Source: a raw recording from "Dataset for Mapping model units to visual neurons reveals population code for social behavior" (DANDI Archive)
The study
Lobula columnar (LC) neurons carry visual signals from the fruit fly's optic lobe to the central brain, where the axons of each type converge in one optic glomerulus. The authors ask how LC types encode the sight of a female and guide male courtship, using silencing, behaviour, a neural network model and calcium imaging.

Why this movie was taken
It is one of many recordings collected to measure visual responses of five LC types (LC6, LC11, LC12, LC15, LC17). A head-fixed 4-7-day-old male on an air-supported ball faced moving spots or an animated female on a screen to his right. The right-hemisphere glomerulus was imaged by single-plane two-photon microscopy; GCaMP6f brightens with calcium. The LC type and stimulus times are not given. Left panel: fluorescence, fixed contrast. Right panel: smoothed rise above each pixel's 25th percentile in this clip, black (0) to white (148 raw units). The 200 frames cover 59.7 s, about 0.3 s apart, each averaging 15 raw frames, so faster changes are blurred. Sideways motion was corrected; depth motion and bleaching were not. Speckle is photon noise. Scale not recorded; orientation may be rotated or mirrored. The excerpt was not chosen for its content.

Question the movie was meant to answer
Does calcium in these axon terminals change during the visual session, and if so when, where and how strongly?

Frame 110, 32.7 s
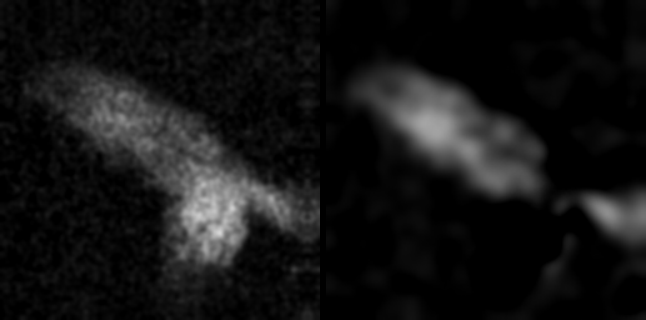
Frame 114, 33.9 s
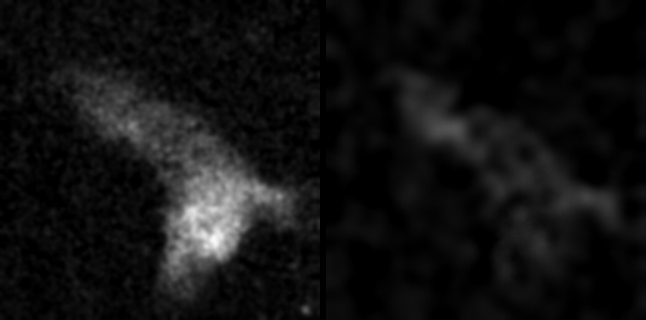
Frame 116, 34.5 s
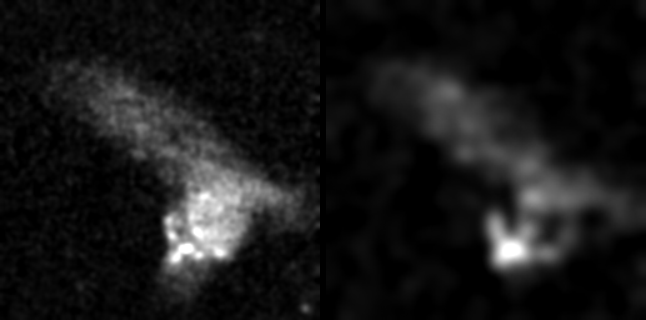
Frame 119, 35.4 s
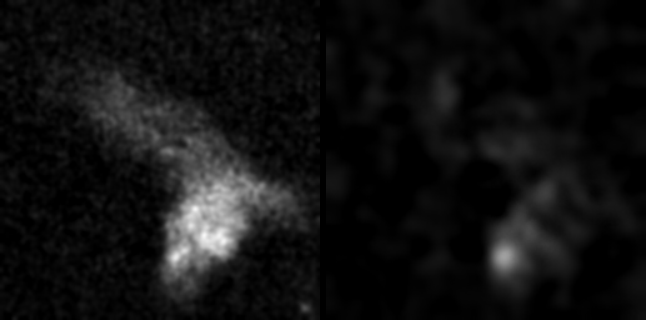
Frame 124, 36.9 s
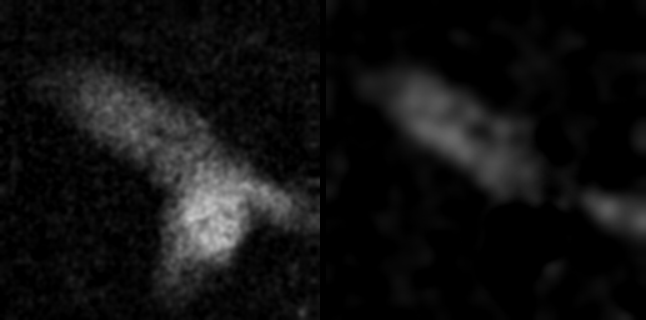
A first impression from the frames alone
One beaded set of boutons flashes as a unit at 31.2, 34.5, 35.1 and 54.9 s. Seen: a chain of bright beads appears within one frame at 34.5 s, tops the rise scale in a forked patch, and has shrunk to one point by 35.4 s. The notes record the same positions at 31.2-31.5, 35.1 and 54.9 s, with the arm in different states, and no beads at 32.7 or 36.9 s when the plane shifted strongly. Known: all axons of an LC type intermingle in one glomerulus, so population imaging normally averages them. Inference: one or a few LC axon arbors are firing nearly alone, which would give a near single-axon readout. A small visual target, spontaneous bursts or a central modulatory input could each do this.

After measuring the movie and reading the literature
Same few nerve endings flash three times
Within a densely packed bundle of visual nerve endings in one fly's brain, the same small cluster of swellings lit up briefly at three separate moments (about 31, 35 and 55 seconds), as expected if only a few of the many nerve fibres there were active, but part of the cluster lit up in only one of the three, so it is not one fixed unit.

The strongest form of the claim, one axon read out almost alone, could not be tested: there is no stimulus log, single-cell label, z-stack or unaveraged frame. What remains is narrower.

The axons of one lobula columnar (LC) type converge in a glomerulus, and imaging usually treats them as one signal. In this single fly a few bright beads on one flank light up in six frames forming three episodes, near 31, 35 and 55 s. The main bead reaches robust z 4.9-8.8. Because the flank was picked after the fact, I let every frame nominate its own four brightest spots and asked when they returned. Five of six event frames pass the 99th percentile of the other 194; frame 106 fails, frame 116 only just passes, and only two or three of the four spots return. Recurrence is real but partial.

The brain moves in depth, and depth explains 31% of flank variation in ordinary frames. It does not explain the events: frames with similar tissue outside the core score -0.4 to 0.5 against 4.4-7.6, and landmarks at frames 105 and 184 barely differ from their neighbours. Matching is weaker for 116 and 118. Sideways shift on the flank is at most 0.1 px. Averaging 15 raw frames could hide a very brief depth jump or merge separate flashes, and blurs onset order; a single plane hides the rest of each arbor; a one-minute excerpt gives only three episodes. Clipping limits peak brightness, not recurrence.

Two parts of the first reading fail. Three beads join in three of three episodes, but a fourth in only one, where it outlasts the others. And the flank is not alone: it supplies 23-46% of the summed rise. A few axons, or one axon with unequal branches plus others, fit better than one isolated arbor. Cause, visual or internal, is untested.

Two of five other movies show beaded flashes; one, rec_16055769, shows a set that returns about 16 s later (79% of beads coincide, 11% by chance). Three show little of this. No claim about LC types follows.

The source paper sums each glomerulus within a hand-drawn region and, in passages read, does not discuss structure inside it. The nearest paper, Morimoto 2020, already separated putative LC6 boutons and found about 30% with focal fields; Wu 2016 saw several axons respond across a glomerulus. What is left is a modest example: recurring bead sets with changing membership. The decisive test is the 50 Hz frames against the stimulus log.

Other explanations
1) Depth motion bringing a static beaded structure into focus. FOR: the plane does move; depth explains 31% of flank variance in ordinary frames. AGAINST: in 4 of 6 event frames (105, 106, 117, 184) depth matching is good and matched frames lack beads; B is absent at f105/f184. About 0.07. A depth jump briefer than one 0.3 s frame is not excluded.
2) Noise, registration jitter or patch selection. AGAINST: 0 negative against 13 positive excursions beyond z 6; flank shift 0.1 px or less; selection-corrected recurrence in 5 of 6 event frames. About 0.01.
3) Spontaneous bursts or central presynaptic drive rather than vision (concerns cause only). About 0.35 given calcium activity; not testable here.
4) Local bouton calcium without an axon-wide spike. Compatible with B behaving separately. About 0.08.
5) Many axons co-active, with the flank merely the sparsest, most visible part. FOR: most of the summed rise lies outside the flank, though diffuse rise may also be depth or out-of-focus light. About 0.1.
6) Non-LC cells labelled by the driver line. Not testable; below 0.05.

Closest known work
NEAREST, PMC7744102 (Morimoto 2020, opened). Same: GCaMP imaging of putative LC6 boutons inside the glomerulus, picked by pixel standard deviation; about 30% have focal receptive fields, no wider than about 20 degrees; dense packing noted. Differs: stimulus-locked maps per bouton; no grouping of boutons into recurring sets in the passages read. LEFT AS NEW: only that one bead set recurs at 3 unpredicted times with changing membership, in 1 movie of this dataset, and a second recurring set in 1 of 5 others.
PMC5293491 (Wu 2016, opened): same: 'looming stimuli evoke responses in several axons that span each glomerulus'; single-cell boutons spread through the glomerulus. Differs: then summed over the glomerulus.
PMC8270923 (Xenopus olfactory glomeruli, opened): same: separating axon terminals by correlated activity. Differs: another system, where presynaptic activity was largely homogeneous.
PMC9651947 (Turner 2022, opened by keyword only): population imaging of optic glomeruli with whole-glomerulus masks.
PMC9849133 (abstract only): positional synaptic gradients of visual projection neurons; not the same measurement.

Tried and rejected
Rejected: 'one unit' (B in 1 of 3 episodes), 'nearly alone' (flank 23-46% of the summed rise), 'four flashes' (3 episodes), sideways jitter. Against my reading and kept: f106 fails the selection test and only 2-3 of 4 brightest spots recur; f65 reaches a marginal 3.5 and f86 a template r of 0.58 without visible flank beads listed; depth R2 0.31. The random forest (r 0.51) used core tissue that can carry the activity itself, so it is weak evidence either way. Whole-core correlations in the main movie are led by depth states (f8-f110 0.61). Core tissue outside the flank recurs only partly (0.25-0.52; null 99th percentile 0.39). Checks ended without results (cause not shown) and were replaced by a check. Eight searches found no closer report than PMC7744102.

